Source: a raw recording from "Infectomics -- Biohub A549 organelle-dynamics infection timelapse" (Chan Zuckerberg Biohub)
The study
The archive films live A549 human lung adenocarcinoma cells on Mantis, a combined label-free and light-sheet microscope. With this marker, 81 fields each were filmed of uninfected cells (well B2), dengue virus, MOI 5 (B3) and Zika virus, MOI 5 (B4).

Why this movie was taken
It is one of the dengue fields, part of a systematic collection and not chosen for what it shows. Left: fluorescence, green = CAAX-mScarlet (plasma membrane), magenta = H2B-IFP (nucleus). Right: label-free phase of the same field, one plane. No channel reports which cells are infected. There are 11 frames, 120 min apart, from 5 h to 25 h after infection (taking the archive's 'hours post perturbation' as the first frame); 0.260 µm per pixel. Fluorescence is a projection that may not span the cells' whole depth, reduced in size, at gamma 0.7 with fixed contrast; the brightest parts can saturate. Bleaching, drift and focus were not corrected. Fields of one well can overlap, so they are not independent replicates.
Question the movie can help with: how, if at all, do the shape, membrane, nuclei, number and phase texture of cells in a dengue-exposed well change over these hours, and does this differ from uninfected fields?

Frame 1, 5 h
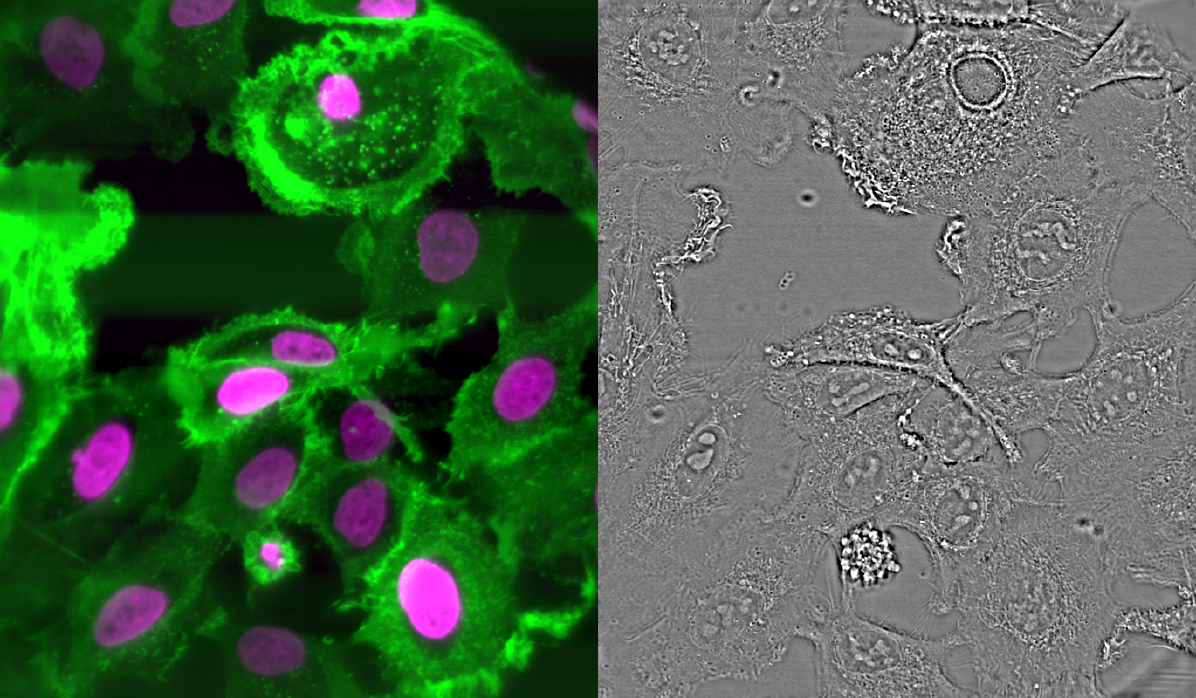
A549 cells are lung epithelial cells that spread flat on the substrate, crawl using actin-driven ruffles and divide. CAAX-mScarlet, anchored by a lipid tail, marks plasma membrane and some internal membranes, while H2B-IFP marks chromatin. Dengue virus is known to enter by endocytosis, release its RNA after endosomal fusion and replicate on remodelled ER. The movie asks whether that cycle, over 5–25 h, alters cell shape, nuclei, number or texture; no marker shows who is infected.

At 5 h most cells look healthy: they are well spread in a loose, incomplete layer, with smooth oval nuclei and distinct nucleoli in phase. Cells bordering the cell-free gap extend ruffled, fringed margins into it, so they are probably motile. The faint band across the gap is probably light-sheet glare, not cytoplasm. Marker brightness differs widely between cells, most simply through unequal expression.

Two cells stand out. One large cell holds many CAAX-positive puncta, probably endosomes or lysosomes, and a big round phase-ringed body, probably a vacuole, beside its small, bright nucleus. A small cell lower down has shrunk into a cluster of blebs around condensed chromatin, consistent with apoptosis. Being already present this early, neither can be attributed to dengue; background stress or death is equally plausible.

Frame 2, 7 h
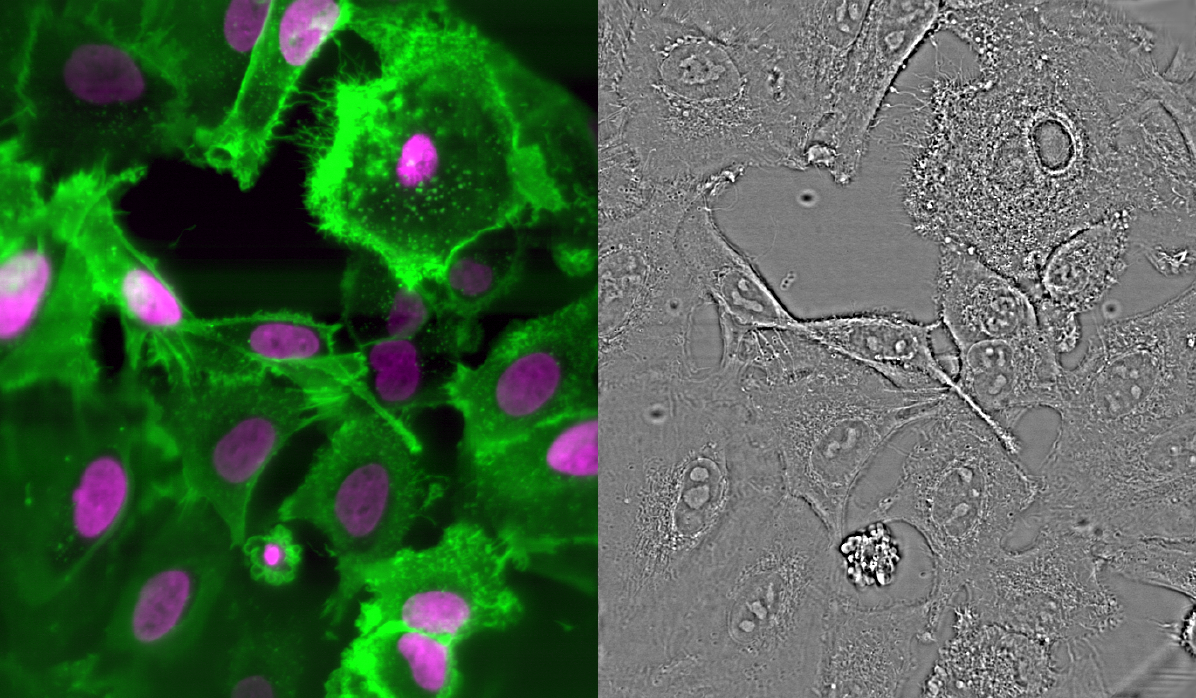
The layer is still crawling and apparently still dividing, which argues against a general cytopathic effect by 7 h. The large, very bright nucleus low in the field has been replaced by two smaller neighbours of similar brightness, with intense CAAX signal where their cells meet. Near the gap, two small, dim nuclei lie where one larger dim nucleus was. Both pairs are probably daughters of divisions completed between frames, though mitosis itself was not captured.

Around the gap, the broad ruffled margin has given way to a stretched cell with a smooth, probably tensed edge, and another cell pushes a long process in from above. The vacuolated cell has moved away from the gap, trailing fine membrane threads, probably retraction fibres. It keeps its puncta and its vacuole, now oval, so that state is persistent but not yet lethal. The blebbed cell's chromatin is more compact, supporting apoptosis, and its neighbours look intact. Early dengue replication could be under way unseen.

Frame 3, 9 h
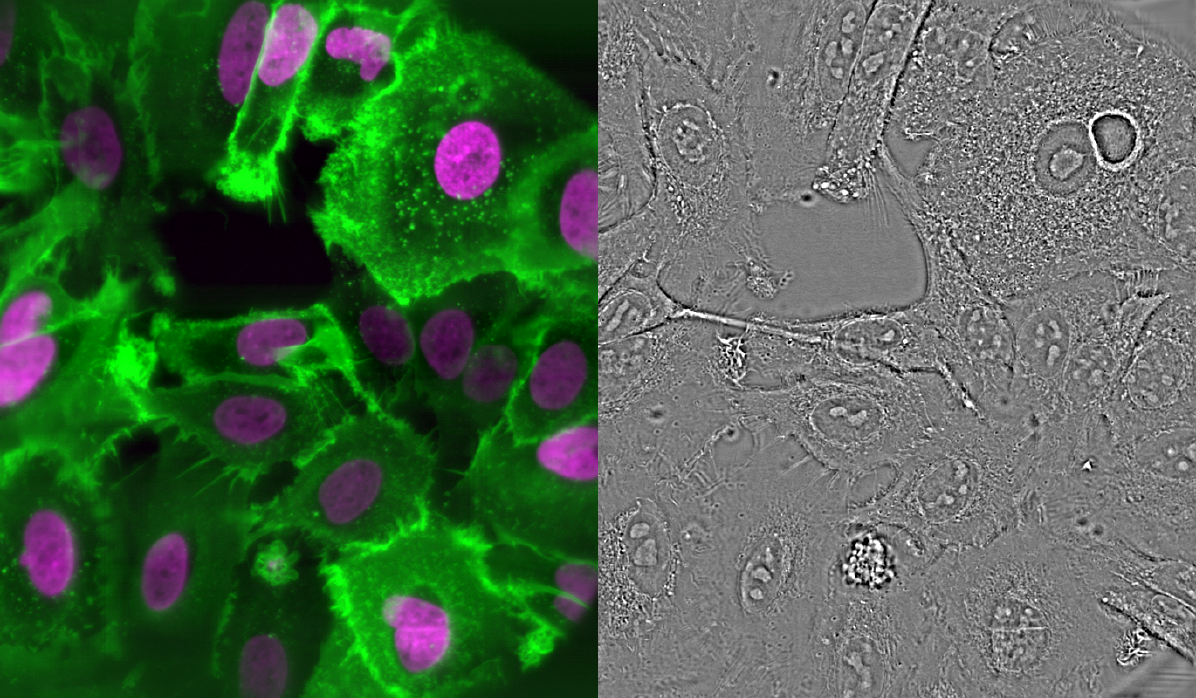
The cells keep crawling and spreading, so at 9 h the movement still looks like ordinary epithelial behaviour. At the gap, the upper cell's process now ends in a dense CAAX-rich ruffle with filopodia, while a dim neighbour extends a thin sheet inward from the left. Smooth concave edges elsewhere are probably held by contractile actin.

The vacuolated cell is still alive: its small, bright nucleus has become large and oval, growing from about 100 to 275 µm² in projected area, with a clear nucleolus, as its rim flattens. The vacuole now lies beside the nucleus, so relief from squeezing, or cell spreading, may explain the change; pyknosis is unlikely.

The blebbed cell has lost its distinct H2B signal while its membrane cluster persists, consistent with late apoptotic breakdown.

The bright lower daughters, which had separate CAAX outlines at 7 h, now share one. Their two nuclei abut, with a fine straight line between them and no boundary reaching the cell edge. The pair has probably re-merged after failed cytokinesis, leaving one binucleate cell, although two closely overlapping daughters remain possible. No dengue-specific change is evident.

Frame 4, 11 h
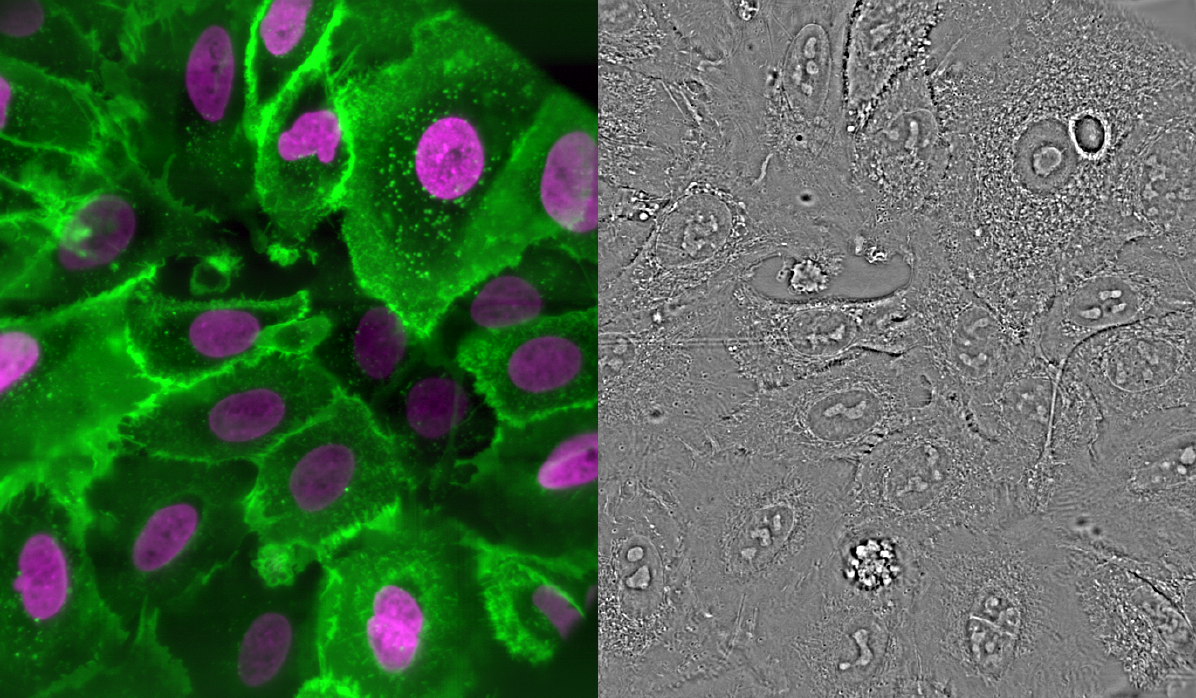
The layer is closing its gap by crawling: neighbours have spread thin sheets into it, leaving only a narrow lens of bare substrate in phase. The cell with the lobed nucleus has moved down beside the vacuolated cell, while the upper cell's long process has withdrawn. Below the gap, the stretched cell has lost its taut edge and now has a broader body with a spiky margin, probably because tension fell as its contacts changed.

In the remaining gap sits a granular body with a CAAX rim and no H2B signal. It is probably a shed cell fragment or debris; its origin is unclear, and a new death cannot be inferred.

The vacuole in the punctate cell has shrunk and its nucleus remains smooth, which argues against progressive vacuolation. The low bright cell still holds two abutting nuclei, each with its own nucleoli, on either side of a straight line, so its probable binucleate state persists. Active spreading shows no general cytopathic effect at 11 h, although infection could still be silent.

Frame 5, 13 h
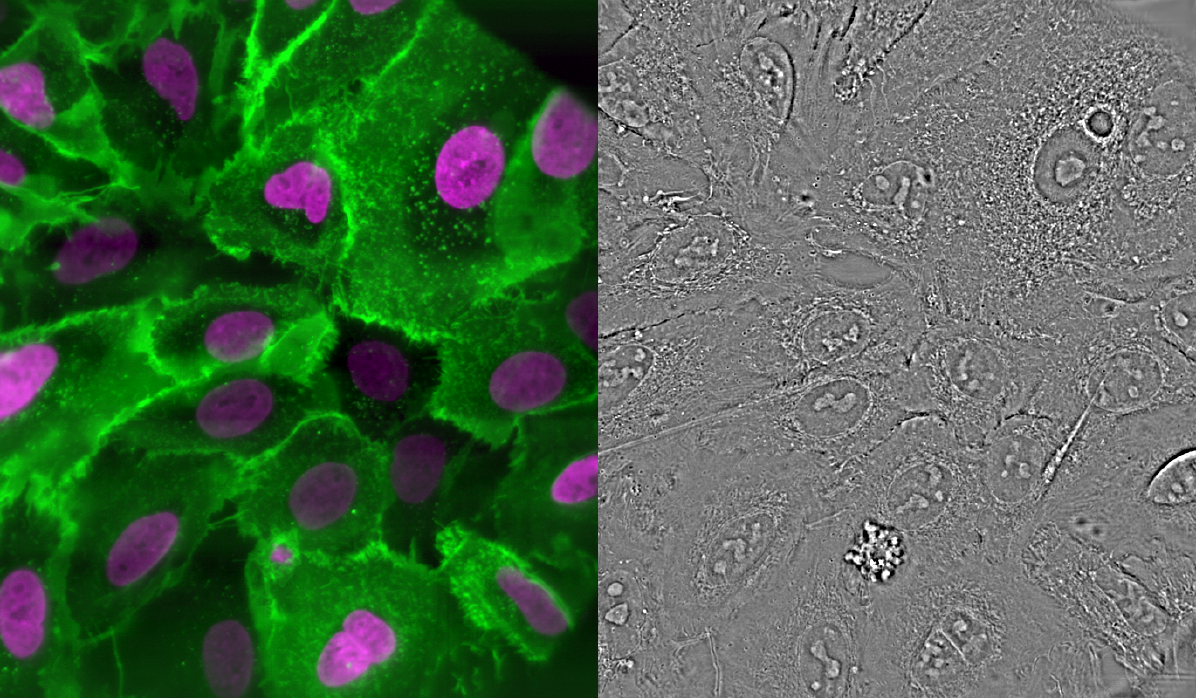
The cells have nearly sealed the gap by spreading rather than dividing. The cell with the lobed nucleus has changed from a narrow, squeezed shape into a broad sheet with a ruffled, CAAX-rich margin, probably by extending actin-driven lamellipodia as space opened. Only a thin lens of bare substrate remains in phase. The granular body has left the gap; whether it floated off or was engulfed is unknown.

The vacuolated cell keeps its puncta and stays well spread, and its vacuole has shrunk to a small dark sphere, so it shows no sign of worsening, though its health cannot be judged from shape alone.

The apoptotic cluster again shows a compact H2B spot, so its chromatin had probably moved out of the imaged depth rather than been lost, as suggested at 9 h. The low bright cell's two nuclei now lie clearly offset within one spread cell, strengthening the reading that it is binucleate.

At the right edge, a cell has gained a bright phase rim beside a smaller nuclear profile; it may be rounding for mitosis or detaching. Elsewhere, no dengue-specific change is evident.

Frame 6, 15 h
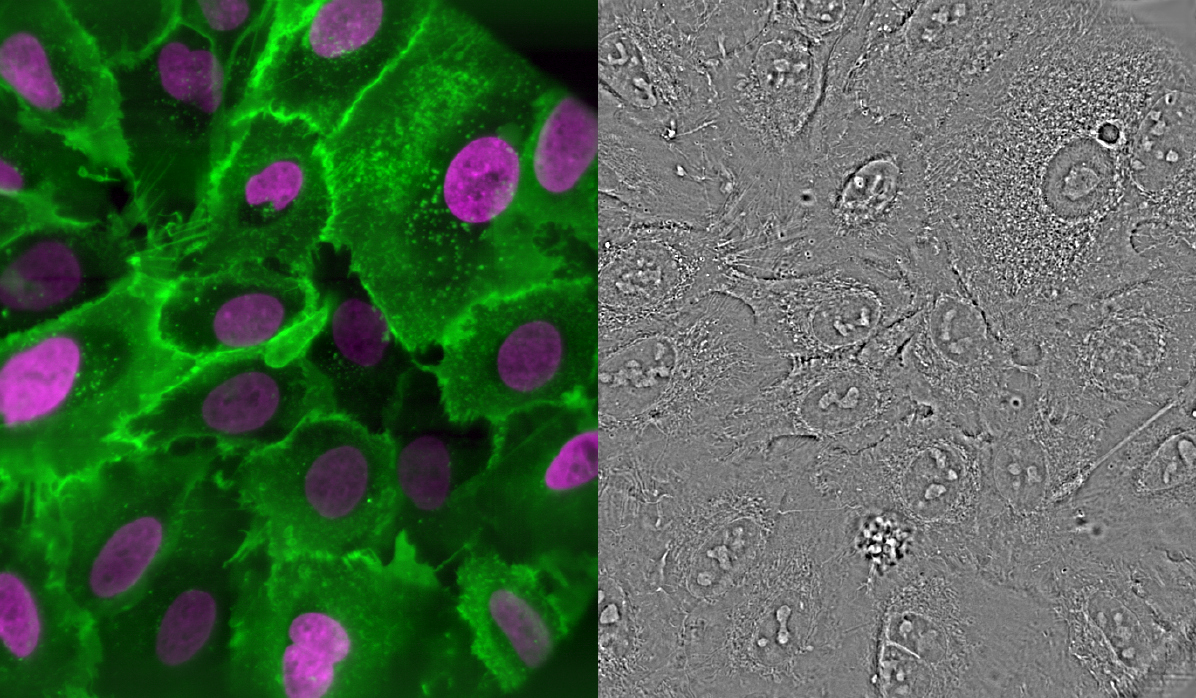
The cells have now closed the gap: the last lens of bare substrate is gone in phase, and margins meet or overlap where it lay. The cell with the lobed nucleus has exchanged its ruffled front for thin, straight CAAX-positive fibres running toward its neighbours. These are probably retraction fibres left as the margin pulled back, although filopodia would look similar. Its nucleus is more compact and sharply outlined in phase, with CAAX puncta in its indentation, perhaps Golgi or endosomes. Local thickening of the cell could explain this; early nuclear stress is possible, but the cell remains attached.

Toward the right, another nucleus has lost the distinct nucleoli and sharp outline it showed at 13 h and its chromatin looks finely mottled, so that cell is probably entering prophase.

The right-edge cell has lost its bright rim and shows clear nucleoli, so the mitosis or detachment suggested at 13 h is not supported. The punctate cell keeps its vacuole and an intact nucleus. The apoptotic cluster persists in phase, but its H2B spot is again undetectable. No new death is evident, so at 15 h there is still no recognisable dengue effect.

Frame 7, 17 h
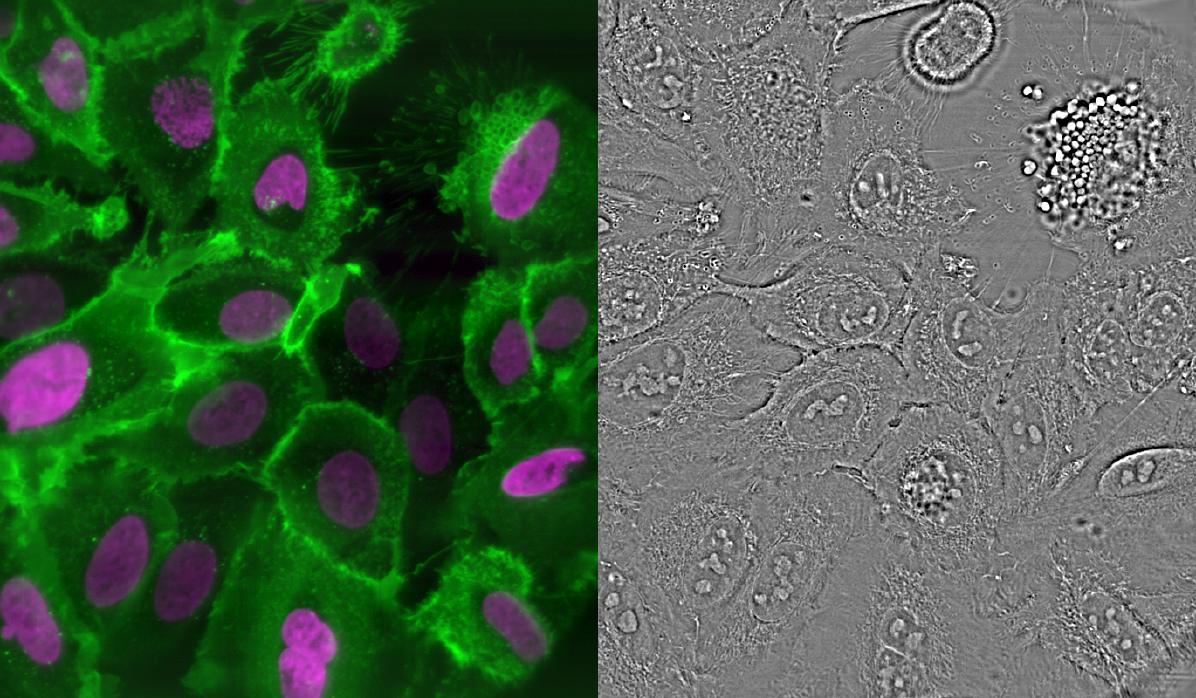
The punctate, vacuolated cell has collapsed. Its broad sheet has contracted into a compact mass of refractile globules and CAAX-ringed blebs, exposing substrate laced with thin retraction fibres. Adhesion and cortical control have probably failed, consistent with early death. The long, smooth nucleus beside the mass lies in the flat cell next door, and its even chromatin matches that neighbour, so the collapsed cell's own nucleus is probably outside the imaged depth and its state is unknown. Because this cell was abnormal at 5 h, dengue may have contributed, but it cannot be credited.

Other cells are dividing. One upper nucleus has resolved into condensed chromatin threads and lost distinct nucleoli, the signature of prophase. At the right, two small, dim nuclei separated by a CAAX-rich boundary replace the one that looked prophase-like at 15 h; each holds about half its H2B signal, so they are daughters. A top cell has rounded up on retraction fibres with faint H2B: mitosis or detachment is possible.

The old apoptotic cluster now overlies a neighbour's intact nucleus, either resting on that cell or engulfed by it.

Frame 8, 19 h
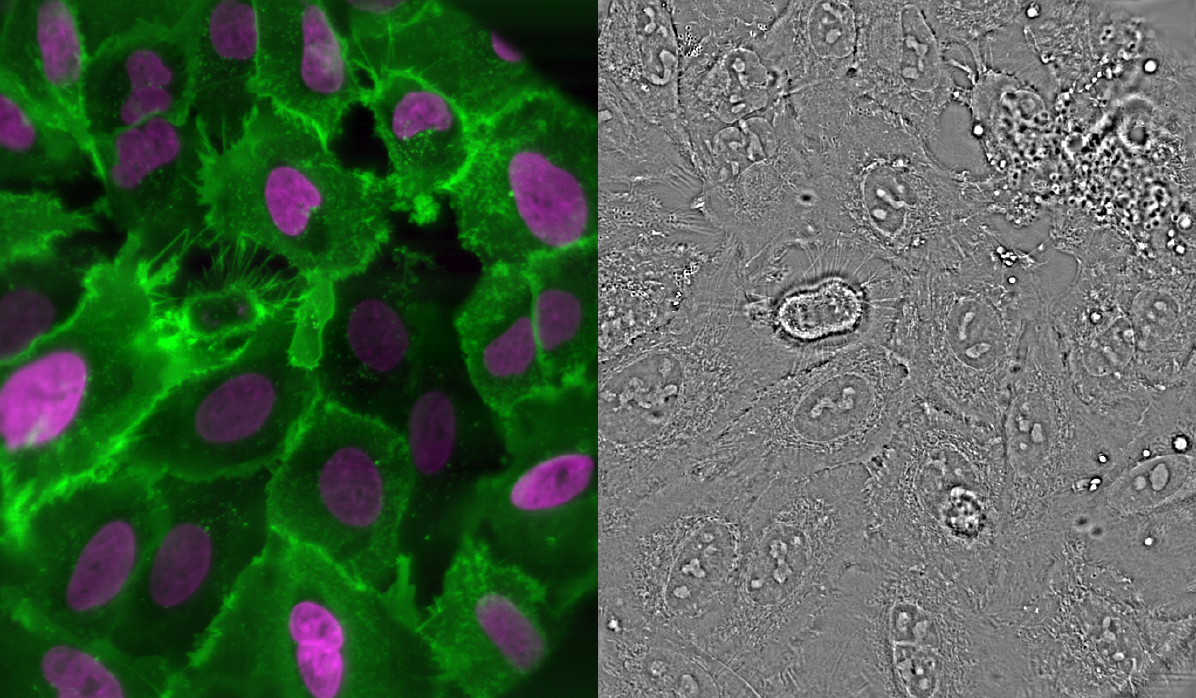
Division is now conspicuous in this field, so dengue exposure has not imposed a general cell-cycle block by 19 h. The prophase cell has finished mitosis: two lobed H2B nuclei with a CAAX boundary between them have replaced its threaded nucleus, a shape typical of nuclei re-forming in early G1. Below, a flat cell has rounded up on retraction fibres. Its elongated, slightly waisted body, with faint H2B near each end, suggests anaphase or early cytokinesis, with most chromatin outside the imaged depth. The rounded top cell is gone; two nuclei of similar H2B brightness, one of them indented beside CAAX puncta, now flank its former site in spread cells. They are probably its daughters, making mitosis likelier than detachment.

The collapsed vacuolated mass has loosened into scattered granules, with refractile droplets nearby and no CAAX outline of its own, consistent with disintegration. It overlies spread cells with intact nuclei, including the large smooth nucleus already beside the mass at 17 h. These cells probably survive beneath a dead neighbour's remains, although survival of the collapsed cell out of the imaged depth cannot be excluded.

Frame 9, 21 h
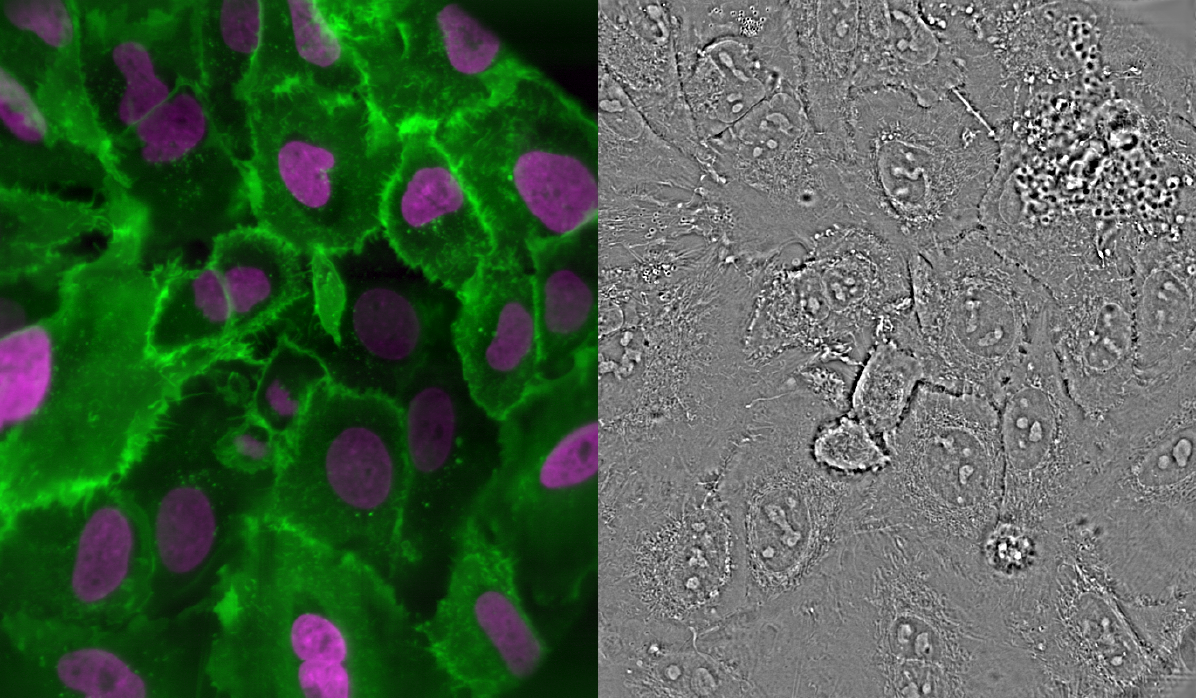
The cells are still dividing at 21 h, so dengue exposure has not stopped the cycle across this field. The rounded cell from 19 h has finished: two reformed nuclei with nucleoli lie either side of a CAAX-rich boundary in respread cytoplasm, confirming mitosis. Just below, a flat cell that had a smooth interphase nucleus two hours ago is gone. Two small cells replace it, each with a compact, blurred H2B mass and still joined near CAAX-rich membrane. They are probably daughters in telophase or very early G1; one remains rounded in phase while the other is starting to flatten.

The upper daughters' nuclei remain lobed, and neighbours have spread over the bare patch beside the granule cluster. That cluster persists across spread cells with intact nuclei and has no CAAX outline of its own, so it is probably what remains of the collapsed cell. The old apoptotic remnant has slid off its neighbour's nucleus to a cell border, favouring surface attachment over engulfment. No dengue-specific change is recognisable, although dividing cells may be uninfected.

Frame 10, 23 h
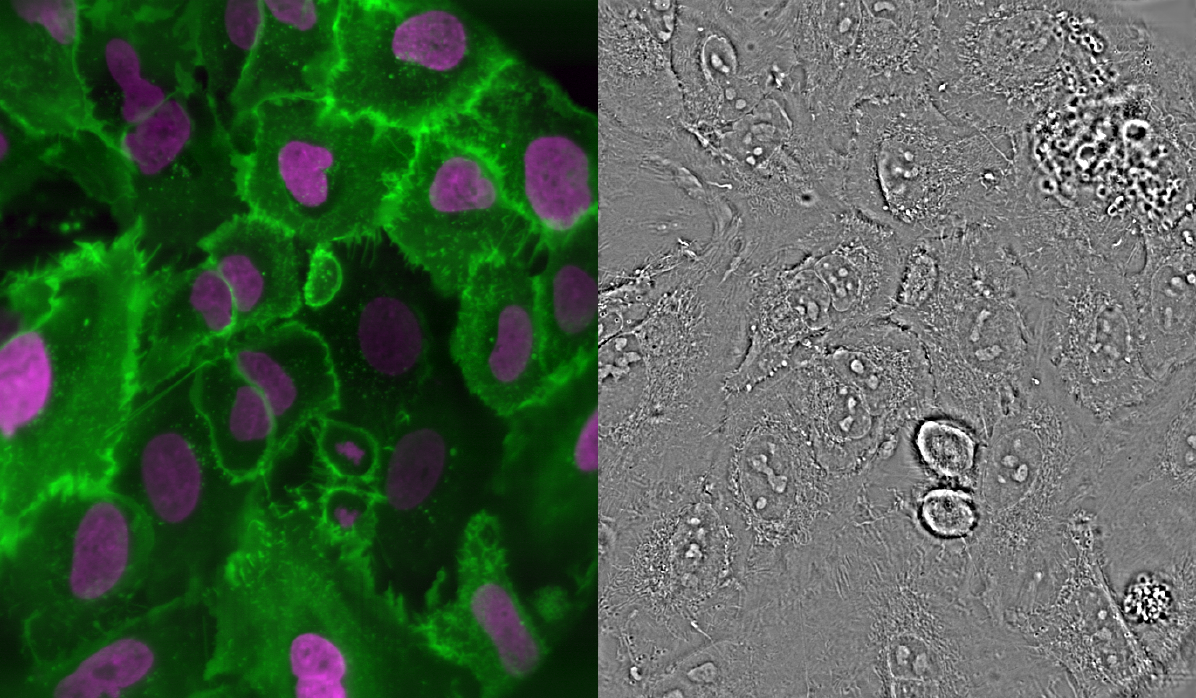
Mitosis continues at 23 h, with flat cells entering and completing it within one two-hour interval. The two small joined cells from 21 h have respread and rebuilt rounded nuclei with nucleoli on either side of a CAAX-rich boundary, confirming they were daughters. The flat cell below them, whose nucleus was smooth and oval at 21 h, has been replaced by two rounded, phase-bright cells, each with a compact, irregular H2B mass. They are probably late-mitotic daughters that have nearly separated; the intact CAAX outlines and paired arrangement argue against apoptosis.

The large left cell has reorganised its upper margin into spikes beside a newly dim area, probably as it or its neighbour retracted, though phase texture there could be a weakly labelled cell. A small CAAX-bright body without detectable H2B has rounded up, perhaps as a cell fragment. The apoptotic remnant has moved to another cell, further favouring loose surface attachment. There is still no recognisable dengue effect.

